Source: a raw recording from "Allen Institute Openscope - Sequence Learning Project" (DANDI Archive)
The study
Head-fixed mice on a running wheel passively watch three 2 s greyscale natural movie clips (A, B, C) while two-photon microscopy images four visual cortical areas. Random-order sessions come before and after training on a fixed A-B-C sequence. The collection was made to ask whether cortical neurons come to predict a learned sequence, and whether this is common to several areas.

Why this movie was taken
It is one recording of many, not chosen for its content, from a random-order session with no earlier training on record, 5 min in. Awake female mouse 688425, 142 days old, Cux2-CreERT2;Camk2a-tTA;Ai93; V1, 175 µm deep. GCaMP6f in upper-layer excitatory neurons brightens when a cell fires. Left: fluorescence. Right: same field as dF/F against each pixel's median in this clip, 0% black to +92% white; flickering speckle is noise. Pixels 1.17 µm; 142 frames over 59.32 s, about 0.42 s apart, each averaging 4 raw frames, which blurs fast events. Motion-corrected, cropped, shrunk and smoothed; no bleaching correction. A is on at 0 s; then from 0.8 s, every 2 s: B B grey B C C grey C A A C C A C grey B A A B A A B A A grey A B A C B. The mouse runs throughout: 3 s means 9-37 cm/s, faster early.

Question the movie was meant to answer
Which cells in this field change brightness, when, and is there any relation to the clips, grey screen or running?

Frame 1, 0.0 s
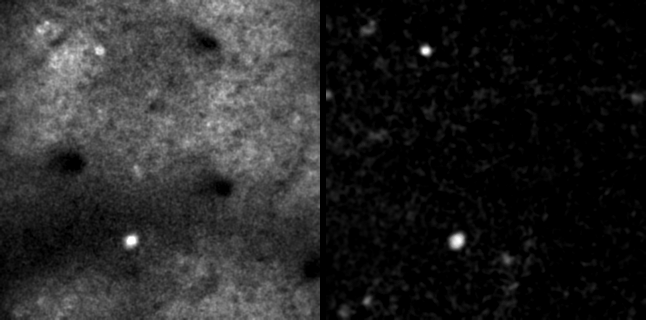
This is layer 2/3 of primary visual cortex, where excitatory pyramidal neurons combine input from layer 4 and neighbouring cells with feedback from other areas. Spikes open voltage-gated calcium channels, and GCaMP6f brightens as it binds the entering calcium, rising quickly and fading over several hundred milliseconds. In other V1 recordings these cells fire sparsely, each preferring particular image features, and running often raises their gain. This mouse has no recorded sequence training, so the shuffled clips probe baseline selectivity and any effect of grey screen or running, before a learned order could build predictions.

With clip A on and the mouse running fast, activity is sparse. Two soma-sized spots stand far above their own medians: one cell in the upper-left tissue, and a stronger one within the dark band. Both are therefore more active than usual, rather than just rich in indicator. A few weaker patches, near the upper-left, right and lower-left edges, may be modestly active cells. The surrounding neuropil, a mesh of labelled dendrites and axons, glows but stays near its median. The round dark holes are probably penetrating vessels, and the band probably the shadow of a surface vessel. Calcium may have risen before the clip began, so one frame cannot assign these responses to A or to running.

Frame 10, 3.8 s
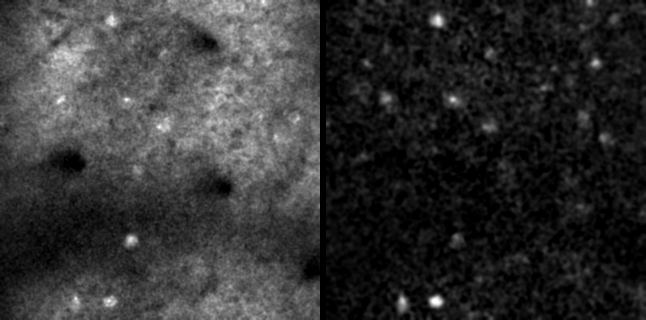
Clip B appears to recruit the same small group of layer 2/3 neurons on both showings, as expected if these cells are tuned to image features at particular moments. About 0.9 s into the first B, a cell near the top left, a neighbouring pair at the lower left and a ring-shaped cell on the right are active. The ring reflects GCaMP6f being kept out of the nucleus. As they fade, a cell at the top edge on the right takes over, firing 1.3 s into the clip (2.1 s), and it too is nearly quiet by 2.9 s. About 0.6 s into the second B, the top-left cell, the ring cell and one of the pair rise again; by 3.8 s the other has joined and the ring cell has dimmed. Steady running alone would not easily explain this on-off-on pattern, though two showings are few.

The repeat is not exact: cells in the upper middle are active at 3.8 s but were not at the matching moment of the first B. The first upper-left cell was quiet by 0.8 s, while the dark-band cell declines over seconds, slower than one GCaMP6f transient, so its firing is probably tapering off.

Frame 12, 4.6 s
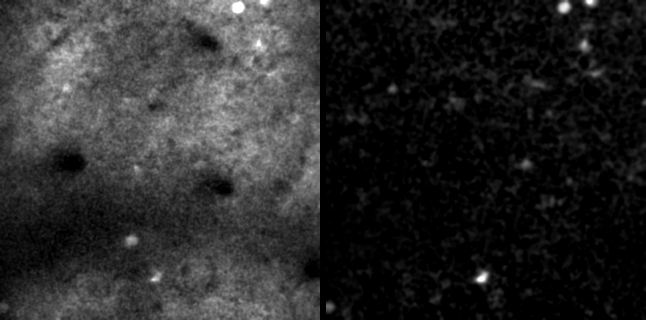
The active group changes over as the second B continues, as expected if different layer 2/3 neurons prefer different moments of the clip. By 4.2 s, about 1.4 s into B, the top-left cell and the lower-left pair are fading, and the top-edge cell on the right fires strongly, at nearly the same moment as in the first B. By 4.6 s that cell is still bright, its neighbour at the edge has strengthened from a weak start at 3.8 s, and a cell just below them and a small cell beneath the dark band have joined. The early cells' loss within about 0.8 s fits GCaMP6f calcium decay once firing stops.

Grey starts only at 4.8 s, so these later responses cannot be caused by the clip ending. A general boost from running would not readily explain why some cells fall as others rise, though spontaneous firing remains possible. The dark-band cell has returned to its median yet stays bright in raw fluorescence. A cell this active raises its own median, so it may not be fully at rest, and it probably also has much indicator.

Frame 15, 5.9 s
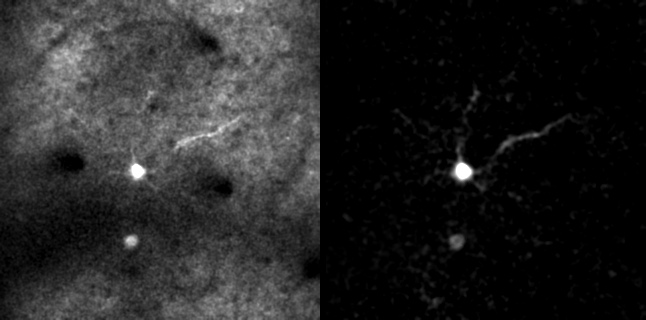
As the screen goes grey, the late-B group falls quiet and one layer 2/3 pyramidal neuron, just above the dark band, fires hard. The top-edge pair is near its median by 5.0 s and the small cell beneath the band by 5.5 s, as expected if their drive ended around clip offset. The new cell shows no clear rise at 5.0 s, is bright by 5.5 s and brighter at 5.9 s, 1.1 s into grey, so it probably fires a sustained burst.

Its processes brighten with the soma: probably spikes propagate back into the dendrites and open calcium channels there. The long right-hand branch looks detached near the soma, so it probably dips out of the focal plane, though it could belong to another cell.

This could be a clip-off response or spontaneous bursting; later grey periods will test it. By 5.9 s the dark-band cell is also rising again without clip A, which weakens any link between its earlier activity and A.

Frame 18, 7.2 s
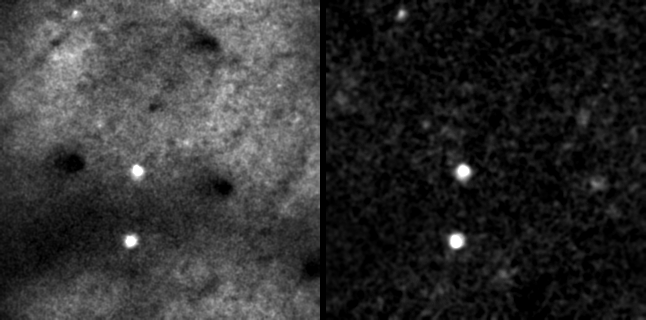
The burst neuron's firing has probably slackened: its dendrites fade by 6.3 s and are lost by 6.7 s, while its soma is still bright at 7.2 s. Thin dendrites clear calcium quickly because they have much membrane for their volume; the soma lags, and its saturated display could hide a decline.

The dark-band cell, still modest at 5.9 s, surges by 6.3 s, during grey, and stays strong into the third B. Its independence from A is now clearer; spontaneous or running-related firing remains possible. A branched process below it brightens at 6.3 s and has faded by 6.7 s, perhaps its dendrite or a neighbour's.

By 7.2 s, about 0.4 s into B, a cell near the top left fires. It lies about 40 µm closer to the corner than the top-left cell of the first two B showings, which stays quiet, so a different neuron opens this B. A hint of it by 6.7 s means its onset is not cleanly locked to B. Neuropil also swings from about 3% below its median early in grey to 6% above, as expected if the clip drives many dendrites and axons too small to resolve.

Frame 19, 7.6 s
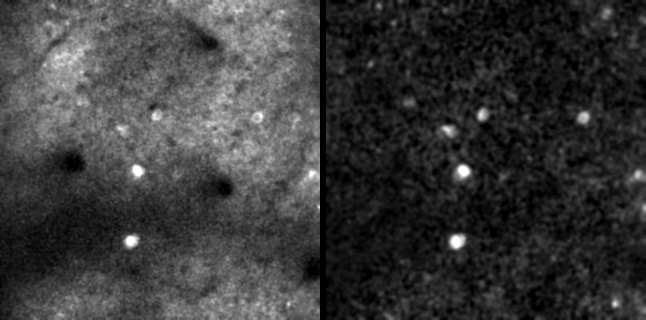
About 0.8 s into the third B, a new, scattered group of layer 2/3 neurons fires, so the population again changes over within a clip. Two cells in the upper middle and one on the right now stand out. The right cell was only a faint patch at 7.2 s and now shows a ring; it is the ring cell from the first two B showings, so it has answered early B three times out of three. The upper-middle cells lie beside, but apart from, those seen at 3.8 s, so they are newly recruited. Cells at the right edge and lower right join too.

The match is partial: the lower-left pair is not clearly active, nor is the top-left cell of the first two showings, and the cell that opened this B has dropped to near its median within 0.4 s. Its firing probably stopped; half-decay times of 140-350 ms have been measured for GCaMP6f in visual cortex (PMC4177405), so one frame is enough. Trial-to-trial variability is common in V1, so B may drive some of these cells only on some showings.

The burst neuron and dark-band cell remain bright through this turnover, which suggests their activity is less tied to B's content.

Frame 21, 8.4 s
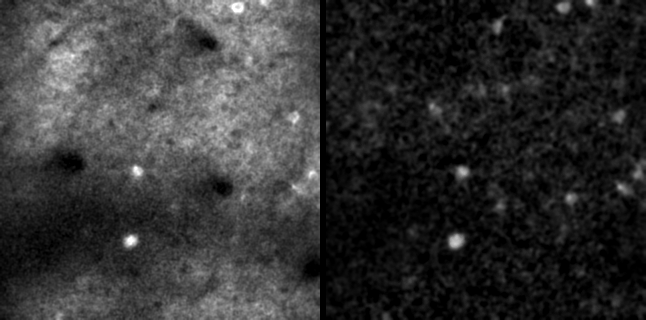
The late-B pattern seen at 2.1 s and 4.2-4.6 s partly returns, which strengthens the case that some of these layer 2/3 neurons are tuned to a particular moment of the clip. The top-edge cell, quiet at 7.6 s, is active by 8.0 s, 1.2 s into B, as in both earlier showings. Its neighbour at the edge strengthens by 8.4 s, again at its strongest late in the clip as in the second B. The small cell beneath the dark band does not clearly return, so the repeat is again incomplete.

Before that, the early-B cells fade: the ring cell and upper-middle pair drop sharply by 8.0 s. A different cell to the right of the ring cell then fires briefly but hard, its processes lighting up with its soma, as does the right-edge cell. Both have dimmed by 8.4 s, while weaker cells rise nearby.

The burst neuron is now clearly dimming, consistent with slackened firing, and the dark-band cell begins to decline too. Both changes occur within B, so neither follows a clip boundary.

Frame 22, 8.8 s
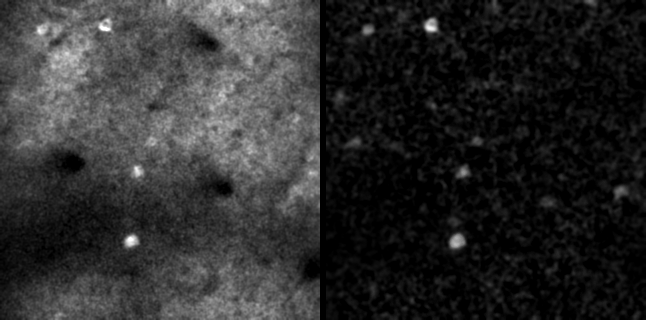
The late-B group switches off as B gives way to C, much as it did when B gave way to grey. The two top-edge cells, bright at 8.4 s, have fallen by 8.8 s, the first to near its median, and the cells above and beside them on the right fade too. Their loss around B's end whichever screen follows fits tuning to a late moment in B. Fading within one frame is what GCaMP6f allows once firing stops, given half-decay times of 140-350 ms measured in visual cortex (PMC4177405).

Two cells near the top left, quiet at 8.4 s, are now active, the one farther from the corner strongly, with a clear ring. C has only just started, and its signal needs time to reach V1 and raise calcium, so these cells are probably firing to late B or spontaneously, although frame averaging leaves a very early C response possible.

The burst neuron keeps dimming while the dark-band cell stays bright, so their slow activity is again decoupled from the clip change.

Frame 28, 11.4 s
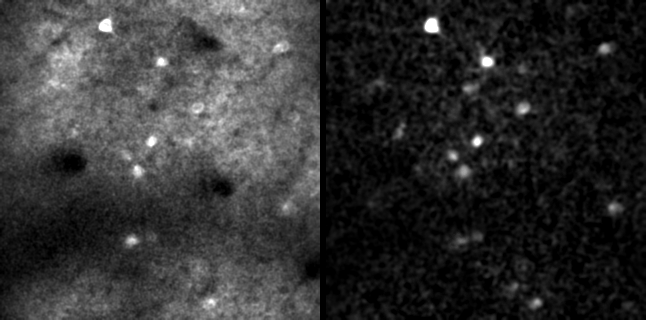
Clip C also recruits a shifting set of layer 2/3 neurons, but its two showings do not yet share a clear pattern. During the first C, an upper-right cell fires at 9.3 s, a central cell at 9.7 s, and two adjacent upper-left cells at 10.5 s. By 11.4 s, about 0.6 s into the second C, a larger scattered group is active.

The top-left ring cell and upper-right cell are active at similar early points in both showings, but neither is locked there: the ring cell waxes and wanes throughout, and the upper-right cell restarts by 10.5 s, before C repeats. A cell beside the burst neuron flares by 10.9 s, too near the clip boundary to assign to either showing.

The burst neuron, nearly quiet at 9.7 s, fires again by 10.1 s during C, which weakens the idea that it signals clip offset. Meanwhile the dark-band cell sinks toward its median. Because these cells change in opposite directions, a uniform running effect explains them poorly.

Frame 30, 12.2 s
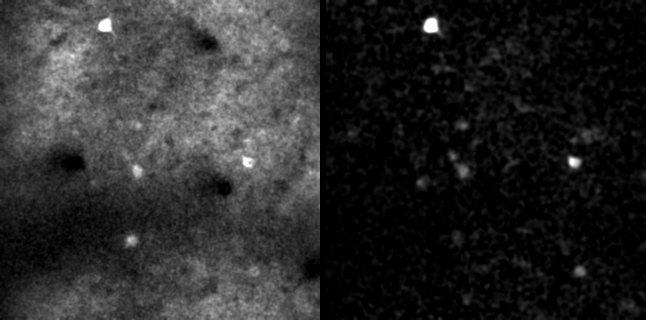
The layer 2/3 group active early in the second C largely falls silent within 0.4 s, and a sparser set replaces it. At 11.8 s, 1 s into C, the central and upper-right cells are lost and the strong upper-middle cell has dropped sharply, while a neighbour of that cell rises. Both are quiet by 12.2 s, as is the ring-shaped cell right of centre, which had outlasted the others. A cell farther right, near its median at 11.8 s, now fires strongly, and a weaker one joins at the lower right.

Such losses fit GCaMP6f decay after brief firing, and the steady top-left ring cell argues against a large focal shift. Grey starts only at 12.8 s, so clip offset cannot explain the turnover. The new right-hand cell was not noted at the matching moment of the first C, so its tuning to C remains unproven.

The top-left ring cell stays saturated, probably firing through most of both C showings, while the burst neuron remains only modestly active.

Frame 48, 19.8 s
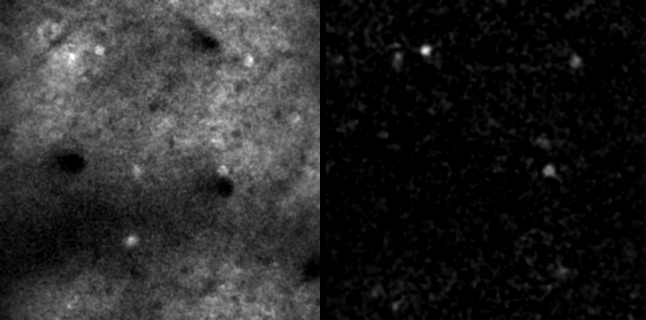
Grey again coincides with a surge in the dark-band neuron. It is faint at 12.2 s, very bright by 13.5 s (0.7 s into grey), still strong at 14.7 s, then declines through C and the first A to near its median by 18.5 s. With the first grey surge, this makes a link to grey or clip offset more plausible, though two cases could still be coincidence. Its slow decline suggests firing that tapers off rather than one transient. The burst neuron shows no comparable burst here, further weakening its clip-off reading. A bottom-edge cell and a left-hand cell also fire during this grey, so a blank screen does not silence the layer.

The top-left ring cell dims by 13.5 s and is quiet by 14.7 s, as expected if clip drive sustained it, though spontaneous firing could also have ended.

At 16.0 s, 1.2 s into the third C, the right-hand cell from 12.2 s fires again at a similar moment, supporting C tuning. Both A showings then bring the first repeatable A response: the upper-left neuron that was bright at 0.0 s, 1.2 s into A, fires at 18.1 s, 1.3 s into A, and again by 19.8 s, 1.0 s into the next, having stayed near its median through the B, C and grey between.

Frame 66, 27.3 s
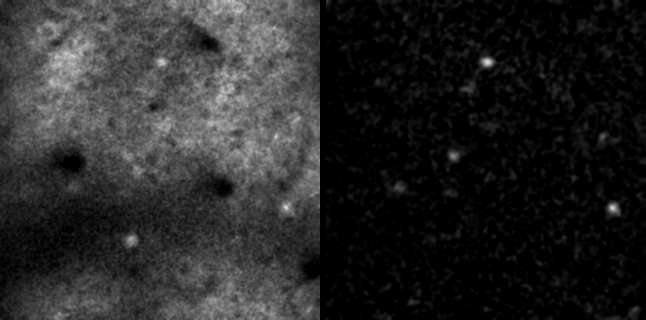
Two upper-left layer 2/3 neurons now strengthen the case for A selectivity. The pair active 1.0 s into A at 19.8 s stays near its medians through two C showings, then is active again at 26.1 s, 1.3 s into the next A. The right-hand member, already seen late in A at 0.0 and 18.1 s, is much weaker this time. An upper-right cell adds to this, firing 0.9-1.0 s into all three of the latest A showings (17.7, 19.8 and 25.7 s).

A cell just above the dark band does the same for C: after firing in the second and third C, it returns at 21.5, 23.1-23.6 and 27.3 s, within the first second of each new C, and is silent during A. Strong upper-middle and right-side cells join it at 27.3 s; the upper-middle one also fired 0.6 s into C at 11.4 s.

The right-hand C candidate is absent at 22.3 s but active at 23.1-23.6 s, earlier in the clip than before, so it is variable. The top-left ring cell fires only late in the second of these C showings (24.4 s). A lower-left edge neuron saturates at 24.4-24.8 s, across the change from C to A; it also fired in B at 8.0 s, so it follows no one clip. The dark-band neuron stays low without grey.

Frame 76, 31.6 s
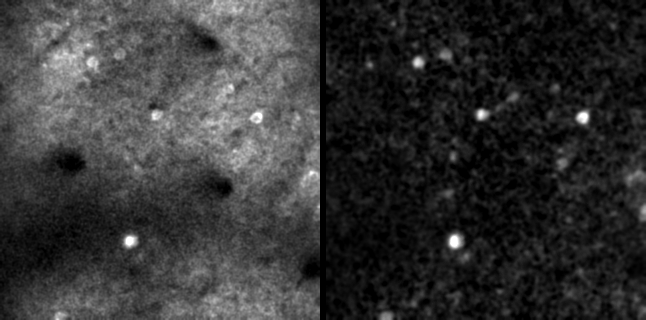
The dark-band neuron surges in grey for the third time out of three, so a link to grey now looks more likely than coincidence. It is near its resting level 1.1 s into grey (29.9 s), clearly active by 30.3 s and saturated by 30.7 s, before B begins. This onset is later than in the second grey, which fits a slow release from clip-driven suppression better than a sharp offset response, though that mechanism is a guess.

Most of the C group is gone by 28.2 s. During grey most cells fall quiet and the neuropil sinks to about 4% below its median, as it did in both earlier greys, apart from a small cell beside a vessel that fires near the end. By 31.6 s, 0.8 s into B, the neuropil has climbed to 8% above, supporting clip-driven activity in the mesh. An upper-middle cell and the right-hand ring cell fire strongly, the same two that fired 0.8 s into the third B. An upper-left cell, weakly active in grey, also strengthens; it lies between the two members of the proposed A pair and is a third neuron, so it does not count against their selectivity.

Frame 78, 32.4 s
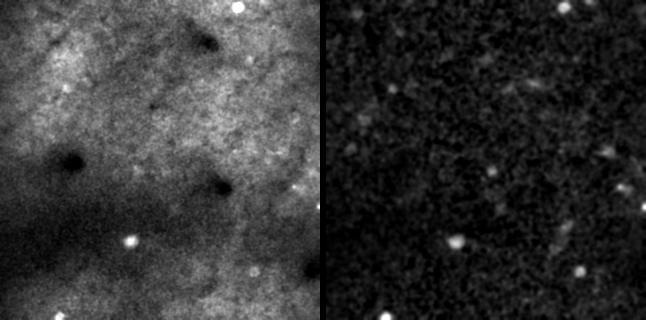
The late-B response returns after more than 20 s of other clips, giving strong evidence for layer 2/3 neurons tuned to particular moments of B. The top-edge cell, near its median at 31.6 s, fires strongly by 32.0 s, 1.2 s into B; it has now fired 1.2-1.4 s into all four B showings (2.1, 4.2, 8.0 and 32.0 s) and during no other clip. By 32.4 s the same weaker neighbour appears beside it, again late in the clip. A did not start until 32.8 s, so neither response can be to the next clip.

Meanwhile the upper-middle and ring cells dim by 32.0 s and are lost by 32.4 s, again handing over from the early-B group, and the upper-left cell fades with them.

A lower-left edge cell surges by 32.0 s and a lower-right ring cell by 32.4 s; the edge cell also fired as C gave way to A, so B is not its only trigger. The dark-band neuron remains active but begins to dim during B, fitting its earlier slow decline after grey.

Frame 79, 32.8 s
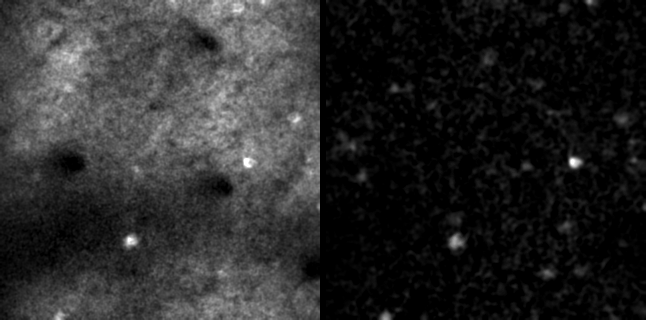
The late-B response ends on schedule again: most of the late-B layer 2/3 group falls toward its medians as A replaces B, as it did before grey and before C. The first top-edge cell drops from saturated to a dim ring, while its neighbour stays modestly active, consistent with its having peaked later. The right-edge and lower-right cells and the lower-left edge cell fade too, and the neuropil falls from 8% to under 2% above its median. A loss this broad in 0.4 s fits a shared drive ending, followed by normal GCaMP6f decay.

Against this decline, one right-hand neuron, undetectable at 32.4 s, now fires hard. Its bright soma surrounds a darker nucleus, and a faint process rises from it, probably a dendrite. It is the right-hand cell proposed for C at 12.2, 16.0 and 23.6 s, so it is not exclusive to C. A has barely begun, so this cell is more likely answering the end of B or firing spontaneously, though frame averaging leaves a very early A response possible.

The dark-band neuron keeps declining across the clip change.

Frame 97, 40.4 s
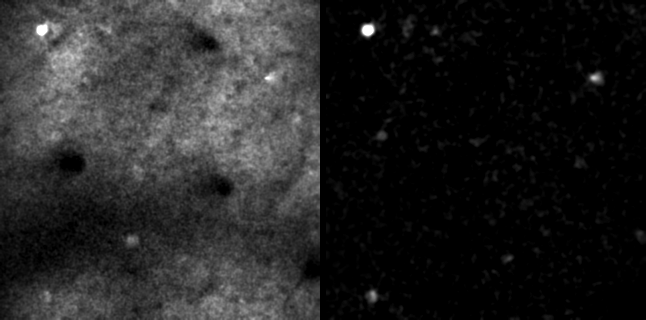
Clip A recruits few layer 2/3 neurons, but several return at fixed moments, so tuning to A looks real. The right-hand member of the upper-left pair fires 1.3 s into the first A (34.1 s) and strongly 1.4 s into the second (36.2 s), matching its earlier A responses. The upper-right A cell fires 0.9 s into the first (33.7 s). A lower-left cell brightens near the end of all three A showings (34.5, 36.6 and 40.4 s), as it did in the three before. The top-left neuron fires at 36.2 s, at the same moment as at 20.2 s.

Some restart just before A: the top-left neuron and the upper-right A cell are both bright at 38.7 s, 0.1 s before A begins, and the top-left one stays so until 40.4 s. Late B may help drive them. A central cell beside the burst neuron also straddles this change and flared in C at 10.9 s, so it is not an A cell.

At 37.9 s, 1.1 s into B, an upper-middle cell fires strongly. It is the one that fired in C at 11.4 and 27.3 s, so its preference for C weakens. The ring cell and the top-edge cell answer this B only weakly, and the neuropil peaks at just 3%; slower running or adaptation could reduce the drive. The dark-band neuron sinks to rest through A and B.

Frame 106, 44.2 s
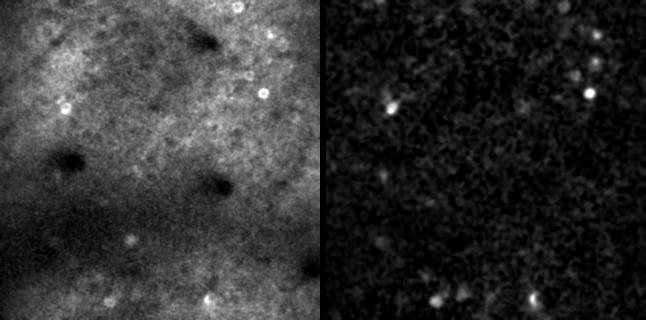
Clip A keeps only a small set of layer 2/3 neurons active, then B recruits a broader one. The top-left neuron dims early in the second A, saturates again 1.3 s into it (42.1 s) and is nearly silent by 42.9 s. A neuron above the left-hand vessel, faint late in the previous A, also returns at 42.1 s, so both may prefer later parts of A. The lower-left late-A cell rises again 1.7 s into this A (42.5 s), its usual moment.

As this A starts, at 40.8 s, a lower-right neuron fires hard and the dark-band neuron jumps by about half of its resting level, then decays over 2 s. This surge is smaller than those in grey but had no grey before it, so a blank screen is not its only trigger.

By 43.8 s, 1.0 s into B, an upper-left and an upper-middle neuron fire strongly, several lower cells join and the neuropil rises. At 44.2 s the upper-middle cell has almost faded while a right-hand cell and the late-B top-edge cell are active. The right-hand one lies about 30 µm from the early-B ring cell and is a different neuron. This again supports a handover within B before A begins at 44.8 s. The upper-left cell spans both moments. The neuropil peaks within this B, as it has in every B so far.

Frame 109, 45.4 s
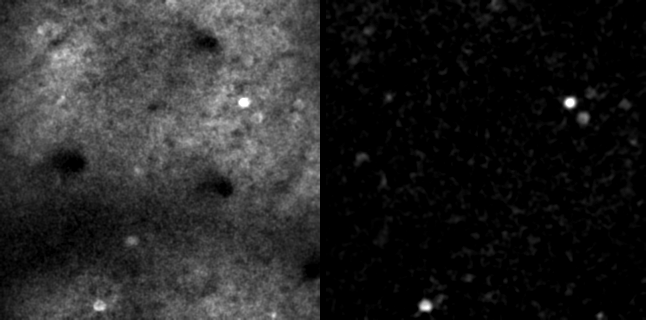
Another late-B handover takes place, and this time a layer 2/3 neuron is caught starting before the clip ends. By 44.6 s, 1.8 s into B, the upper-left, top-edge and bottom-edge cells have largely faded and the right-hand cell from 44.2 s is dimmer. A neuron beside it begins to brighten, with a faint process. It saturates by 45.0 s and stays strong at 45.4 s, 0.6 s into A, so A did not trigger its onset, although A could help sustain it. It lies about 70 µm from the neuron that flared at 32.8 s as B gave way to A, so two different cells fired at those two changes and neither has yet repeated there. It also fired 0.9 s into A at 25.7 s. A weaker neighbour joins by 45.0 s: the early-B ring cell, which missed its usual moment in this B.

At the lower left, one cell stays active across the change to A, then falls silent as an adjacent cell fires by 45.4 s.

The neuropil falls at the end of B, recovers briefly at 45.0 s and falls again. The flicker is unexplained, but the wider pattern holds: it has peaked within all six full B showings and sunk in all three greys, which fits clip-driven activity in the mesh. The dark-band neuron stays quiet.

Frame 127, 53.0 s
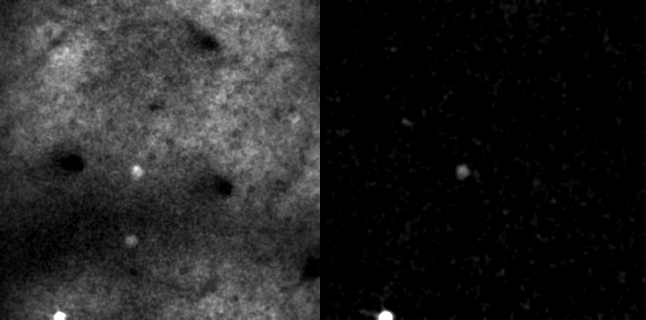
The burst neuron above the dark band fires strongly in grey again, with the same detached-looking branch to its right and short processes at its soma. It is near its median 0.4 s into grey (49.2 s), rises by 49.6 s, is saturated by 50.5 s, still bright 0.9 s into A and modest by 53.0 s. As in the first grey, the branch brightens only at the start of the burst (49.6-50.1 s) and is lost by 50.9 s while the soma stays saturated. Two such matched events make it likely that the branch belongs to this neuron. It did not burst in the second grey and has also fired during C, so grey may permit these bursts rather than reliably drive them. A cell to its right fires in this grey, as it did more weakly in the second.

The dark-band neuron shows no surge in this grey, so its surges in three of four greys make a link only probable.

Late-A neurons return on each side of grey. The upper-left A cell, the top-left neuron and the one above the left-hand vessel fire 1.2-1.6 s into A (48.0-48.4 s), and the first two again 1.4 s into the next A (52.2 s). A lower-left edge neuron rises by 52.6 s, before B begins, and saturates at 53.0 s with a process visible, so B did not trigger it.

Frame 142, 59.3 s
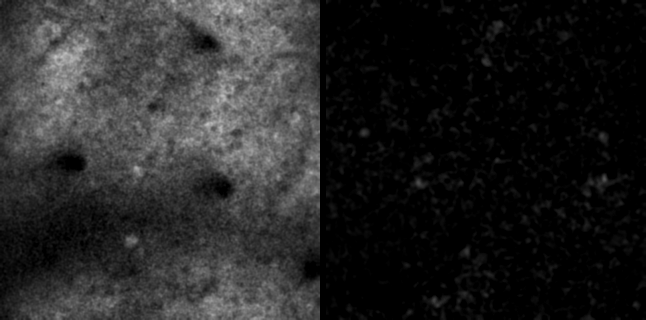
Layer 2/3 activity passes through small groups as B, A and C play, and several pairings of cell and clip moment recur. At 53.9 s, 1.1 s into B, the upper-left neuron active at 43.8 s fires strongly, one of the lower-left early-B pair returns and an upper-middle cell is weakly active, while the burst neuron and lower-left edge cell fade.

The top-left neuron is bright from 0.7 to 1.6 s into A (55.5-56.4 s), again supporting A tuning, and the upper-left A cell joins at 56.0 s, 1.2 s into the clip. The lower-left late-A cell peaks at 56.4 s too, but it also fired at 54.7-55.1 s, across the change from B to A, so its late moment is only a preference.

At 57.2 s, 0.4 s into C, an upper-right cell fires hard and the neighbour of the burst neuron brightens, as both did early in earlier C showings. That neighbour has now fired in six of seven C showings.

At 59.3 s, 0.5 s into B, only faint cells appear. Most early-B cells have peaked 0.6-1.0 s into the clip, so the movie probably ends before they would respond, and this frame cannot show whether B failed. The dark-band neuron stays at rest without grey.

